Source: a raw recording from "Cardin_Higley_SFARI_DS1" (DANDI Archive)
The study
MeCP2 regulates gene expression; its loss causes Rett syndrome and its excess MECP2 duplication syndrome. The collection compares large-scale neocortical activity in awake, head-fixed control, MeCP2 knock-down and MeCP2 overexpression mice.

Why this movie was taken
It is one of many recordings, not chosen for its content. Mouse 403 is a male from the CRISPR MeCP2 overexpression group. Both hemispheres of dorsal neocortex are seen from above; the picture may be rotated or mirrored. GCaMP brightens with pooled neural activity; each pixel mixes many cells. The authors corrected for blood flow, but midline and rear-vein changes are likely residual blood signal, and mottling is noise. Left: fluorescence, gamma 0.7. Right: dF/F against each pixel's clip mean, smoothed, -3.0% (black) to +4.4% (white), so grey is average, not rest. The clip covers 59.7 s in 200 frames, about 0.3 s apart, each averaging three raw frames taken at 10 Hz; image lines were subsampled and enlarged. No motion or bleaching correction was added; spatial scale is not recorded. No stimulus is listed. The wheel ran mainly at 0-6 and 12-20 s, with slight movement near 28-30, 48-50 and 54-56 s. Face movement was lower around 24-28, 30-34, 44-48 and 56-60 s, and highest at 40-42 s.

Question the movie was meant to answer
How does activity vary across the dorsal neocortex over time, and does it relate to running or face movement?

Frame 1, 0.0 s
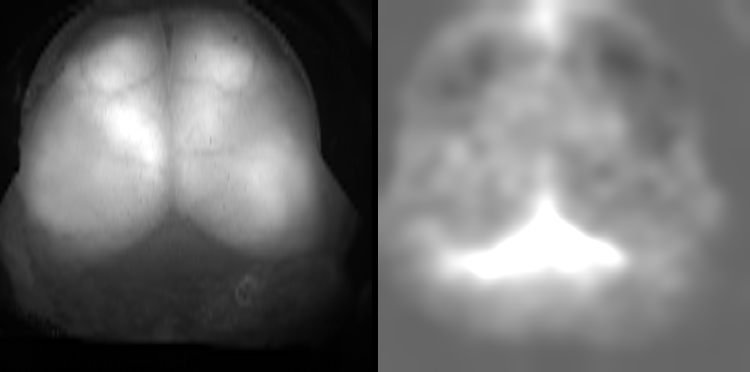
The two dorsal cortical hemispheres lie either side of the midline sinus, with frontal and motor areas toward the nose, somatosensory cortex at mid-length and to the side, and visual and retrosplenial areas toward the rear. When neurons here fire or receive strong input, calcium enters and GCaMP brightens, so each point reports the summed activity of many cell bodies and their processes. In other mice, locomotion and facial movement accompany raised arousal, which cholinergic and noradrenergic axons signal across the dorsal cortex (PMC10238096), and together with thalamic and corticocortical input these shift activity across wide areas. The recording tests how such patterns follow behaviour in a mouse overexpressing MeCP2, although one animal cannot show what the extra protein does.

The mouse is running as the clip opens, yet its cortex is not uniformly active: medial and central areas sit about 2% above their clip average, while anterolateral frontal patches sit only at or slightly below theirs. The raw brightness differences probably reflect indicator expression and optics more than firing. The strongest signal follows the junction of the large veins behind the cortex and extends up the midline, so it is probably residual blood signal, perhaps from vessel volume or oxygenation changing during the run, rather than a burst of neurons.

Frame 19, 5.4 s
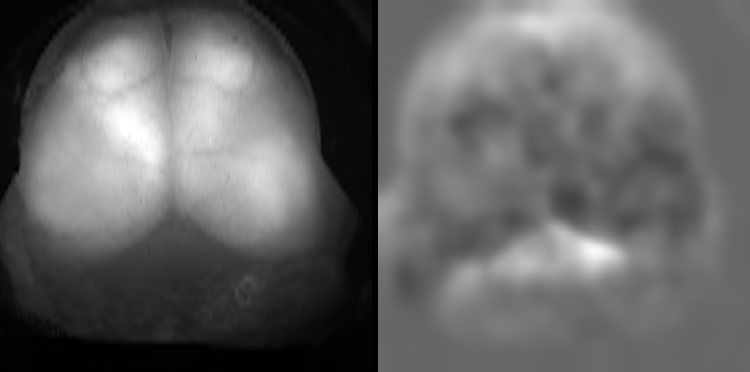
The cortex changes regionally during the run, so locomotion does not hold it in one steady active state. The anterolateral frontal areas dip together in both hemispheres at about 0.9 s, recover within a second, and dip again more weakly near 4.2-4.5 s, while central cortex stays about 1-2% above its average. By 5.4 s the pattern has reversed: the frontal margin is brighter, and central and posterior cortex has fallen to about average, slightly below it in places. The wheel averages 16 cm/s over 2-4 s but only 3 cm/s over 4-6 s, so this reversal comes as the mouse slows, and waning locomotor drive is a plausible cause. Paired frontal dips could reflect shared callosal or thalamic input; in other mice lateral motor cortex likewise does not follow arousal as medial sensorimotor cortex does (PMC11209646). Imperfect blood correction could contribute, but a sideways brain shift is unlikely because the surface vessels keep their place.

A small patch beside the rear midline, probably retrosplenial, is clearly darker on one side from about 4.5 s. It adjoins the vein junction, whose signal fades over the same second, so a vascular contribution is likely.

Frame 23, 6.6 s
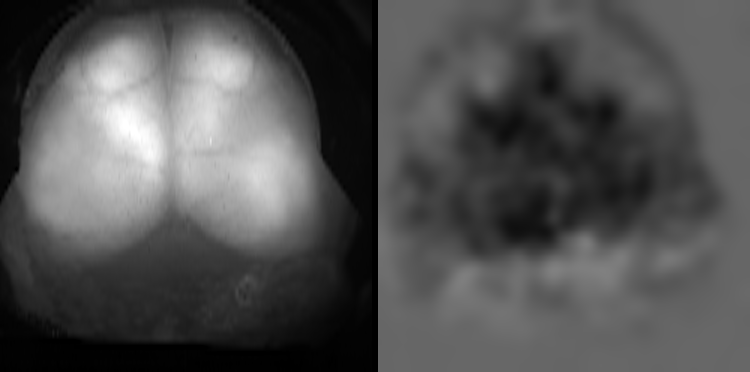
The cortex drops into a widespread low-activity state in both hemispheres as the run winds down, the wheel having slowed to a mean of 3 cm/s over 4-6 s. Central activity is about 1% below average from 5.7 to 6.0 s. By 6.3 s GCaMP has fallen further in central frontal/motor areas and beside the rear midline, and by 6.6 s the drop reaches about 2% across medial motor, somatosensory and retrosplenial cortex, approaching the bottom of the scale in places. Such a shared fall suggests the loss of a common drive, perhaps locomotion-linked thalamocortical input, with calcium clearing from many cells after firing slows. Face movement stays as high as during the run, so a general collapse of arousal is less likely. The far lateral cortex and anterolateral frontal areas stay nearer average, so the fall is not uniform.

The vein-junction signal fades over the same second, so a blood-volume change may contribute to the cortical drop. The deepest retrosplenial darkening is now on the opposite side of the midline from the earlier patch, which weakens any reading of that patch as a stable one-sided response.

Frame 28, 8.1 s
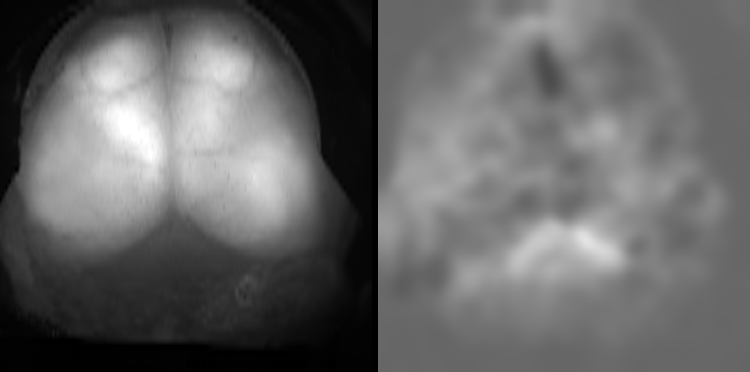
The cortex climbs out of its low state almost at once, although the mouse is no longer running. GCaMP recovers across both hemispheres between 6.6 and 6.9 s, nears its average by 7.2 s, and after a mild medial dip around 7.8 s rises slightly above average over lateral and central cortex by 8.1 s. This weakens my earlier link to lost locomotor drive, which should have kept activity low during rest. A brief, widely synchronised lull in firing, followed by renewed thalamocortical and recurrent excitation, fits better; facial movement, which is still high, could contribute. Medial retrosplenial cortex lags, staying below average while lateral areas recover.

Along the rear cortical margin, signal rises on one side from 6.9 to 7.5 s, fades by 7.8 s, then spans both sides in an arch at 8.1 s. Such quick switching at a vessel-lined edge is faster than typical vessel dilation, so venous pressure changes or imperfect blood correction probably contribute. The dark streak at the frontal midline may also be vascular.

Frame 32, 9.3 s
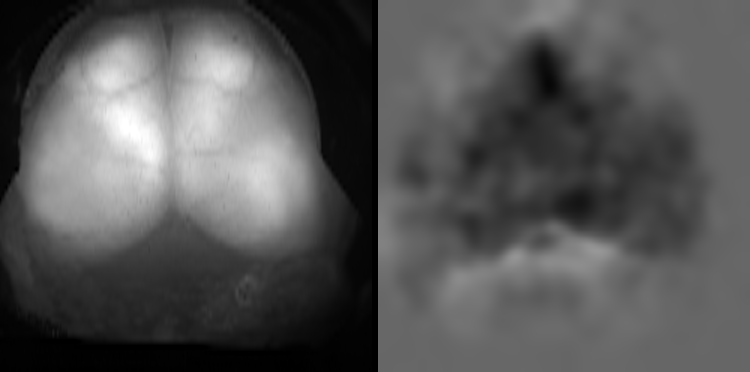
The cortex slides into a second widespread low-activity state, now while the mouse is not running, so the end of a run is not required to produce one. GCaMP is still close to its clip average over most cortex at 8.4 s, drops below it across medial and lateral areas by 8.7 s, and keeps falling through 9.3 s in both hemispheres. The anterolateral frontal margins stay near average, so the quieting mainly involves medial motor, somatosensory and posterior cortex. Slow, shared lulls occur in quiet wakefulness in other mice; here, falling arousal or thalamocortical drive is probable, but two dips about 2.7 s apart do not establish a rhythm.

The rear vein signal stays above average this time, which weakens my suggestion that a shared blood-volume change explains these drops, although local blood effects remain possible. A retrosplenial patch on one side darkens from 8.4 s, ahead of the wider fall. The frontal midline streak darkens, partly recovers and darkens again, a separate time course that keeps a vascular source likely.

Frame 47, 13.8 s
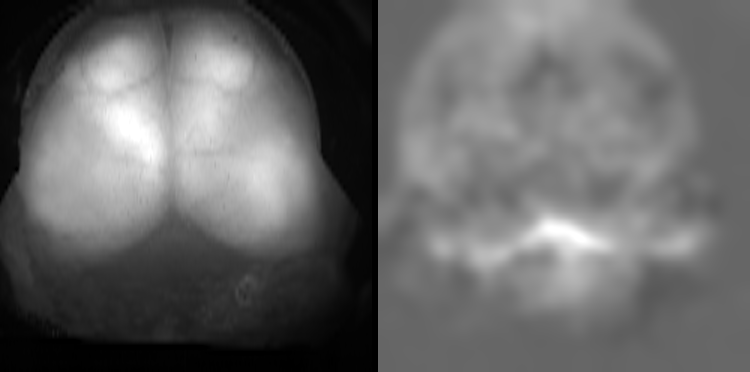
The cortex sinks to the bottom of its second low-activity state at about 9.6-9.9 s, about 2% below average centrally, eases through 10.8 s, and leaves it in both hemispheres at about the time the mouse runs again. The low outlasts the first lull, but GCaMP is near average over central cortex by 11.4 s, ahead of the 12-14 s window in which the wheel first moves. In other mice, arousal and cortical activation often precede locomotion, so preparation to run is a probable cause; the earlier recovery at 6.9 s led to no run, so such a rise does not by itself predict one.

Retrosplenial cortex again lags, still clearly low at 11.1 s and partly so on one side at 11.4 s. During running, GCaMP rises modestly above average, with paired central motor/somatosensory patches at 13.2 s that keep their level at 13.8 s while the surrounding cortex catches up, suggesting shared bilateral drive.

The rear vein margin swings from dark, most strongly on one side, to strongly bright between 13.2 and 13.8 s, probably through venous blood signal, not neuronal firing.

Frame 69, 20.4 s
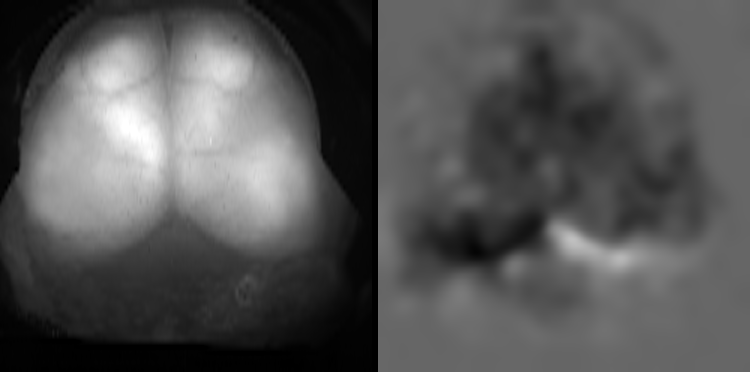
The cortex surges early in the second run, fluctuates while the mouse keeps running, then drops into a third widespread low state as the wheel stops at about 20 s. At 14.4 s GCaMP peaks about 4% above average in a central motor/somatosensory patch of one hemisphere and 3% in its counterpart, with frontal and lateral cortex also raised, consistent with a burst of motor drive and sensory feedback. Central cortex is slightly below average by 15.9 s and rises again by 17.1-18.0 s, so sustained running still does not hold activity steady. At 18.3 s lateral, probably somatosensory, cortex is brightest in one hemisphere, perhaps reflecting uneven sensory input. Medial motor and somatosensory areas are clearly low by 20.4 s. Both run endings now coincide with a fall, which partly revives waning locomotor drive as one cause, although the dip at rest shows it is not the only one.

Anterolateral frontal areas are raised with the surge, fall below average in both hemispheres from 15.6 to 17.1 s, and dip again near 18.6-18.9 s. The rear veins flare at 14.4-15.0 and 16.8-17.4 s, so vascular signal may inflate the posterior rises, but frontal cortex is high in one flare and low in the other. The vein margin ends bright on one side and dark on the other, an uneven venous signal.

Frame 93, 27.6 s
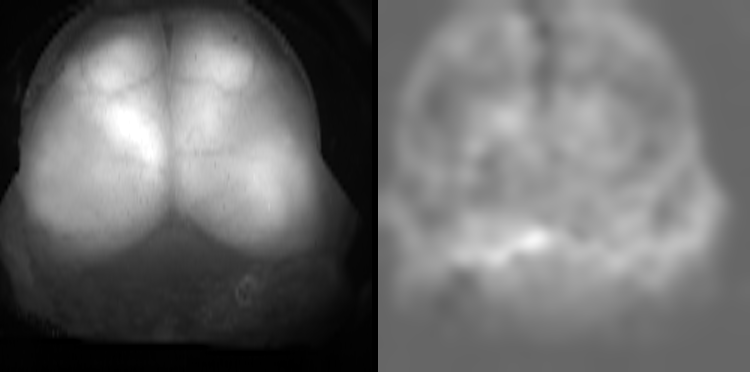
The resting cortex keeps cycling between low and recovered activity, then rises as a whole just before the wheel moves slightly near 28 s. The post-run low persists at 21.6 s and eases by 22.8 s. From 22.8 to 24.0 s frontal areas are 1-2% above average in both hemispheres while posterior cortex stays lower, so frontal networks can be active without the rest, perhaps through shared callosal or thalamic input. Most cortex is low again at 25.2 s and partly recovered by 26.4 s, during reduced face movement, which fits falling arousal; the low at 20-22 s came with an active face, so not every low does.

Between 27.3 and 27.6 s GCaMP jumps by 2-3% across central cortex of both hemispheres, with paired motor/somatosensory patches. As before the second run, rising arousal or movement preparation is probable, although face movement is still listed as low. The rear veins swing from very dark at 25-26 s to bright, and tissue behind the cortex brightens too, so blood signal may inflate this rise, especially posteriorly.

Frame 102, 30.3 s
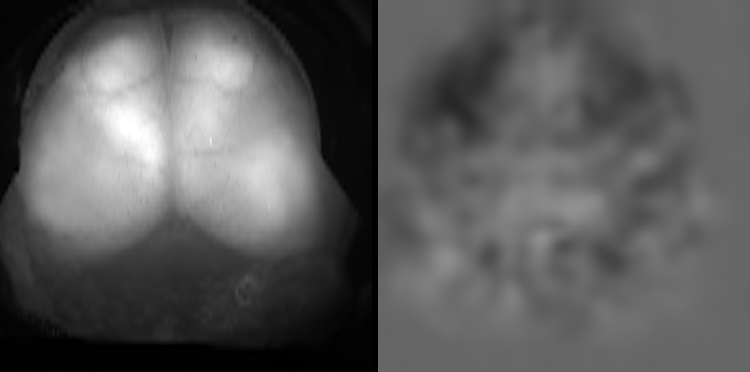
The cortex answers the slight wheel movement with a regionally ordered surge in two pulses, then returns toward average as the movement ends. GCaMP peaks at 28.5 s in paired central motor/somatosensory patches, about 4% above average, which fits limb movement commands and sensory feedback reaching both hemispheres. By 28.8 s those patches are fading, while lateral cortex of one hemisphere, probably somatosensory or neighbouring auditory, reaches more than 4% and its counterpart less than 2%. An uneven whisker, body or sound input could explain this, but nothing here identifies one.

The lateral area stays about 3% above average through 29.4 s, when central cortex is rising again, and at 29.7 s a second pulse lifts central, lateral and posterior cortex on both sides by 2-3%, so drive returns before the movement ends. Anterolateral frontal areas dip at 29.1-29.4 s, join that pulse briefly, and are clearly low by 30.3 s, so these dips are not limited to sustained running. The rear veins and frontal midline darken sharply together at 28.2 s and rebound within 0.3 s while the cortex stays above average, so this is probably venous signal and the first cortical peak does not simply follow it; the veins do flare with the second pulse and may inflate it.

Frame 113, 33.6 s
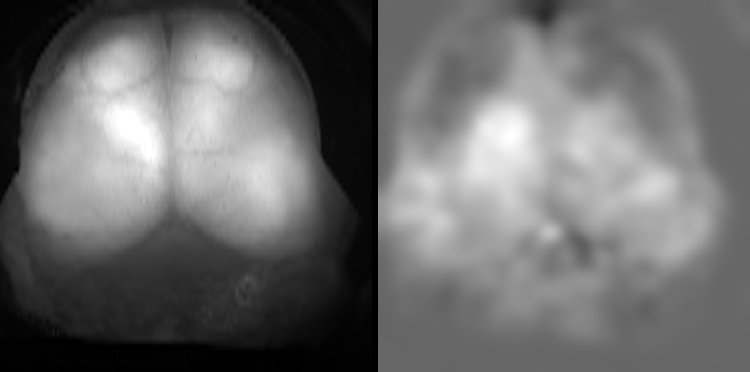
The cortex settles into another low state, then leaves it within about 0.6 s in a surge involving both hemispheres. From 30.9 to 33.0 s GCaMP is low in anterolateral frontal, central and lateral areas, by up to about 2%, while medial posterior cortex stays close to average. This differs from the earlier lulls, which spared the frontal margins, so probably not every lull reflects the same loss of drive. Frontal areas remain low at 33.0 s.

Central cortex is already above average at 33.3 s. By 33.6 s the central motor/somatosensory patches reach about 4% in one hemisphere and nearly 3% in the other, and lateral cortex brightens on both sides; anterolateral frontal areas recover only to about average. The wheel averages -1 cm/s over 32-34 s, a slight backward roll, while face movement is low, so a limb or postural adjustment is a probable trigger, with a spontaneous rise in arousal as the alternative.

The rear veins are still dark at 33.3 s, when central cortex has begun to rise, and rebound only with the next step. The surge therefore does not start as a shared blood signal, although blood may inflate its later part.

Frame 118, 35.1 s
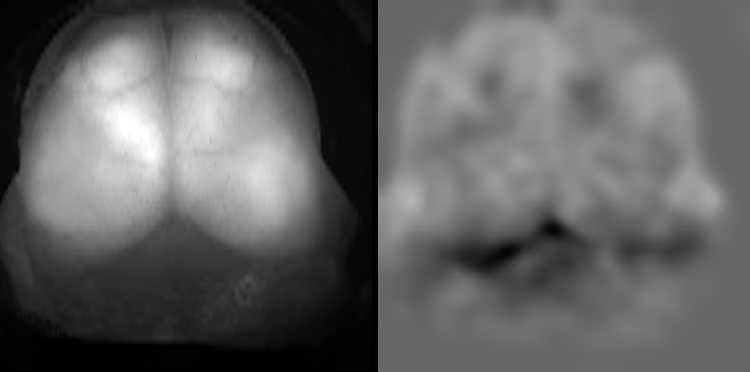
The cortical surge peaks within about 0.3 s and then subsides, central cortex fading first and anterolateral frontal cortex peaking last. At 33.9 s GCaMP is highest in the paired central motor/somatosensory patches, about 4% above average, and lateral cortex is already strongly raised. By 34.2 s the central patches are falling while the far lateral edges hold about 3.5% on both sides, and by 34.5 s the frontal areas reach their own peak of about 2.4%. The pulse near 28.5 s also faded centrally before it faded laterally, so movement followed by sensory feedback or corticocortical spread is plausible, though here lateral cortex outlasts central cortex more than it follows it. The surge starts before the listed low-face-movement period ends at about 34 s, but during the slight backward wheel movement.

By 35.1 s most cortex is slightly above average, without an immediate lull. The rear veins flare at 33.9-34.2 s, along with tissue behind the cortex, then turn very dark at 34.5 s while frontal cortex is still at its peak. Blood signal may therefore inflate the peak, but it does not explain the frontal rise.

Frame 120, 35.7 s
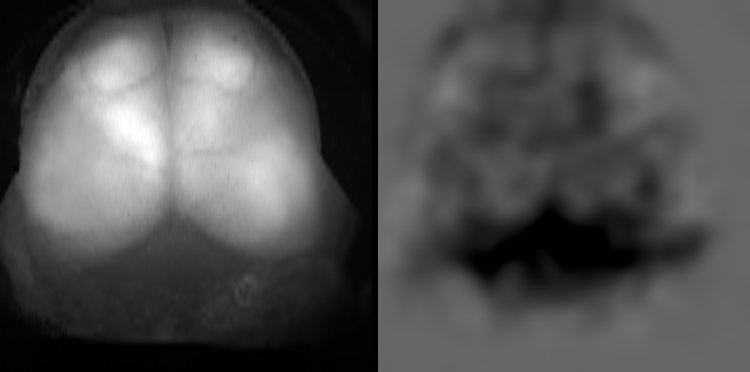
The cortex slips from its post-surge level into a mild widespread low, about 1.8 s after the peak at 33.9 s. Paired patches in medial frontal/motor cortex are already lower than their surroundings at 35.1 s. GCaMP eases toward average across both hemispheres by 35.4 s, then falls moderately below it over medial motor, somatosensory and posterior cortex by 35.7 s. Anterolateral frontal areas stay near average, as in the lull at 9.3 s and unlike that at 30.9-33.0 s. Fading recurrent excitation or thalamocortical drive after the surge is probable. The wheel is still, but this is outside the listed low-face-movement periods, so a quiet face is not an obvious cause.

The rear veins, already dark, reach the bottom of the scale between 35.4 and 35.7 s, and the frontal midline darkens too. Blood signal therefore probably deepens the last step of the fall, especially in posterior cortex, though the motor patches dimmed before it.

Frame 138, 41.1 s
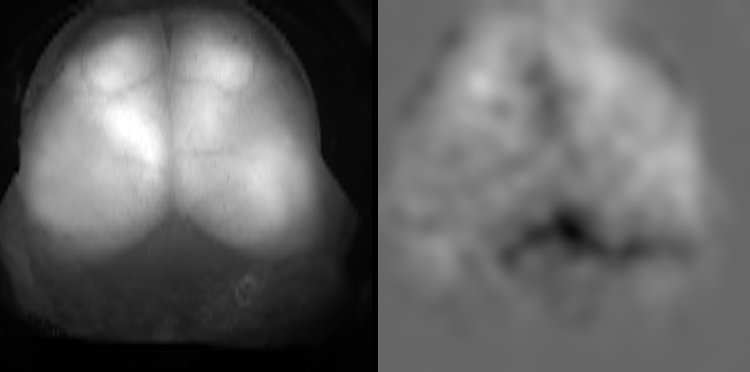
Anterolateral frontal cortex becomes strongly active while the rest of the cortex falls quiet, before activity spreads across both hemispheres. The low state lasts through 36.6 s and eases by 37.5 s. By 38.4 s one frontal patch is very bright and its counterpart only modestly so; the leading patch peaks near 4% at 39.0-39.3 s and the two are nearly matched by 40.2 s, while central, lateral and posterior areas sink below average. These patches probably include anterolateral motor cortex, where in other mice most recorded neurons change firing before licking starts (PMC10255067), with callosal and thalamic loops linking the two sides. They rise before the listed face-movement peak at 40-42 s, so preparation for facial movement is plausible.

The patches have faded to about 1% by 40.5-40.8 s. At 41.1 s frontal cortex rises again, now as part of a spread that brings most cortex above average, more so laterally in one hemisphere, consistent with arousal and facial sensory feedback while the wheel is still. The rear veins stay dark throughout, so the frontal activation does not follow their signal; their partial rebound could inflate the late rise.

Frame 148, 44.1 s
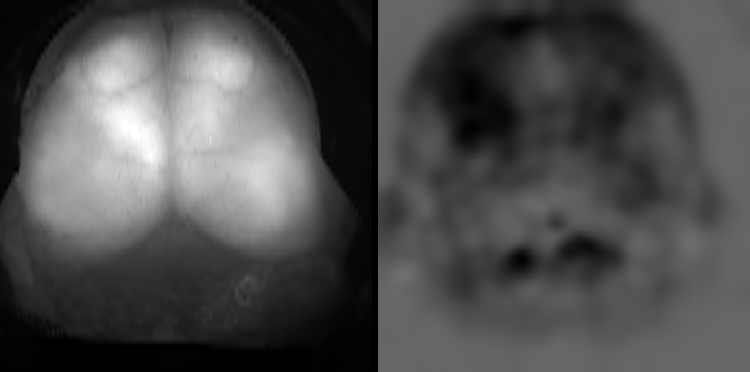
The spread becomes a cortex-wide surge at the listed face-movement peak, after which anterolateral frontal cortex stays active and then swings from the most active region to the quietest. At 41.4 s GCaMP is raised by 2-4% over frontal, central and lateral cortex of both hemispheres, highest in one lateral band, consistent with orofacial motor commands, sensory feedback and arousal. By 42.0 s the frontal patches persist while central areas return to about average and posterior cortex falls below it. The stronger patch, peaking above 4% at 42.3 s, is now in the hemisphere that was weaker at 39 s, so neither side leads consistently. Since this activity outlasts the 40-42 s peak, it is unlikely to be preparation alone.

Frontal cortex of one hemisphere drops below average by 42.9 s, whereas the other stays above it until 43.2 s. Central and posterior cortex rises meanwhile, but the rear veins and midline flare at 43.2 s, so blood signal probably inflates that rise. By 44.1 s frontal and central motor cortex is deeply low, more so in one hemisphere, while medial posterior cortex stays nearer average, resembling the lull at 30.9-33.0 s. Falling arousal and motor drive as the face quiets is probable, although the frontal drop began earlier.

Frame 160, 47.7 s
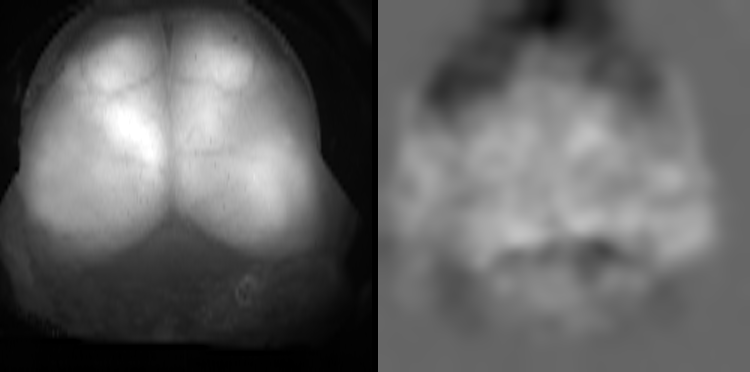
The cortex stays in its frontal-weighted low state for about 2 s, then recovers from back to front just before the wheel moves slightly near 48 s. Motor and central somatosensory areas are lowest around 44.4-45.0 s and remain low through 46.5 s, consistent with low arousal while the face is quiet. Posterior cortex, probably visual, is less suppressed, and a small patch in one hemisphere stays slightly above average from 45.3 s, so local thalamic or recurrent input may persist there.

Posterior cortex is back at average by 47.1 s, and by 47.7 s GCaMP is raised over central, lateral and posterior cortex of both hemispheres, while anterolateral frontal areas remain low. As before the wheel movements near 12 and 28 s, rising arousal or movement preparation is probable. The lagging frontal areas contrast with their early activation around the face-movement peak, suggesting a different motor drive.

The rear veins rebound with the final rise, so blood signal may inflate it, but the posterior patch brightened while they were still dark.

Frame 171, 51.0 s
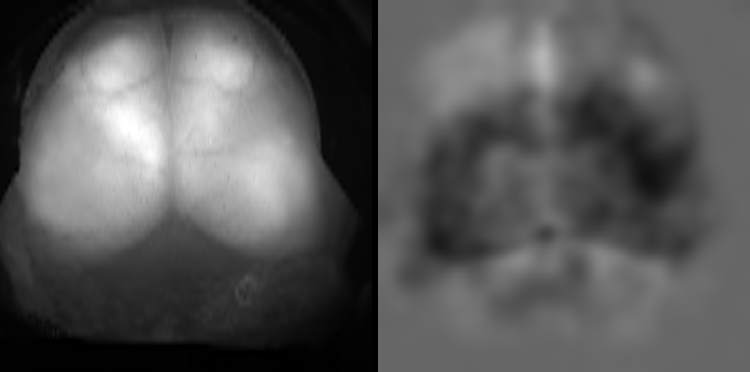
The cortex rises further as the wheel moves slightly, with posterior cortex peaking after central cortex, then falls into a widespread low as that movement ends near 50 s. At 48.3 s GCaMP is raised 2-3% over central, lateral and posterior cortex in both hemispheres, consistent with arousal and sensory feedback. At 48.6 s posterior, probably visual, cortex jumps to nearly 4% on both sides, perhaps because arousal and self-motion signals reach visual areas strongly. By 48.9 s it is still the brightest region while anterolateral frontal areas are deeply low, another frontal dip accompanying wheel movement. The rear veins peak only at 48.9 s, as posterior cortex starts to fall, so blood signal may exaggerate this front-to-back contrast without starting it.

The surge has largely subsided by 49.2 s, rebounds weakly at 49.5-49.8 s, and frontal areas recover by 49.8 s. Lateral, probably somatosensory, cortex dims first at 50.4 s; by 51.0 s the low includes medial motor areas, while anterolateral frontal cortex stays at or above average. Every wheel movement so far has been followed by a low, but lows also came without movement, as at 8.7 and 44 s, so waning arousal or sensory drive is only one likely cause. The rear veins fade steeply over the same second, so a blood contribution to the fall remains possible.

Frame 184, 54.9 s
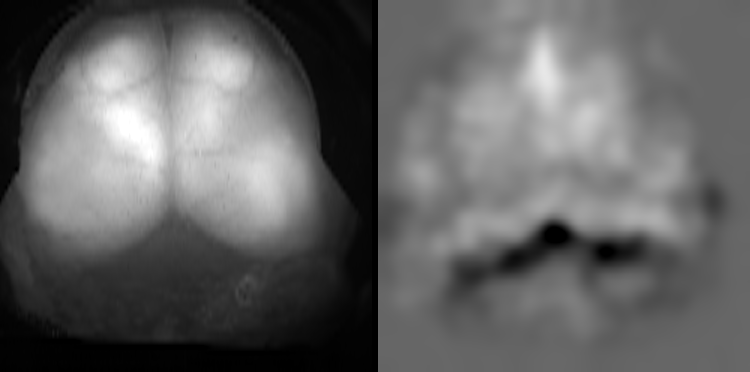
Anterolateral frontal cortex activates in both hemispheres while the rest of the cortex sinks deeper into its post-movement low. From 51.3 to 51.9 s paired, well-matched frontal patches stand about 2% above average, roughly half the strength seen at 39-42 s, while motor, somatosensory and posterior areas are about 2% below. The patches soften by 52.2 s, with the surrounding low still deep, and lose most of their contrast by 52.8 s. Callosally or thalamically linked premotor activity, perhaps for a facial movement, is probable, but no face-movement peak is listed here, so that link remains a guess.

The cortex then recovers over about 2 s, this time from front to back, unlike the back-to-front recovery at 47.7 s. Frontal areas are about 1% above average by 53.7 s, just before the slight wheel movement, and by 54.9 s GCaMP is raised across both hemispheres, including central motor/somatosensory cortex. Rising arousal and movement drive are probable. The rear veins stay very dark as the cortex brightens, so a shared blood signal is unlikely.

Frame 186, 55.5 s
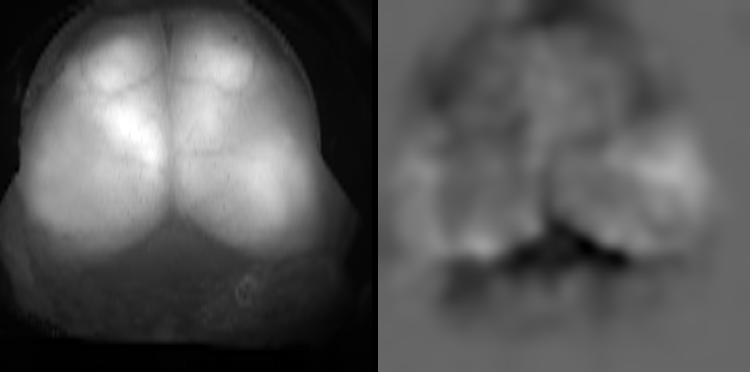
The cortical surge shifts from central to lateral areas within about 0.6 s while the wheel is still moving slightly. Central motor/somatosensory GCaMP is already fading at 55.2 s, as lateral cortex stands out on both sides. By 55.5 s central areas are close to average and one hemisphere's lateral cortex, probably somatosensory or neighbouring auditory, is clearly the most active region. This repeats the central-then-lateral order and the one-sided bias seen near 28 s; near 34 s lateral cortex only outlasted central cortex. A movement command followed by sensory feedback or corticocortical spread therefore remains probable, with uneven whisker or body input as one possible source of the asymmetry.

Anterolateral frontal areas dip below average on both sides by 55.5 s, again during wheel movement. The rear veins stay dark throughout, so they do not track the lateral shift. The bright frontal midline streak at 54.9 s fades within 0.3 s and is probably vascular, so it may have inflated the earlier medial frontal rise.

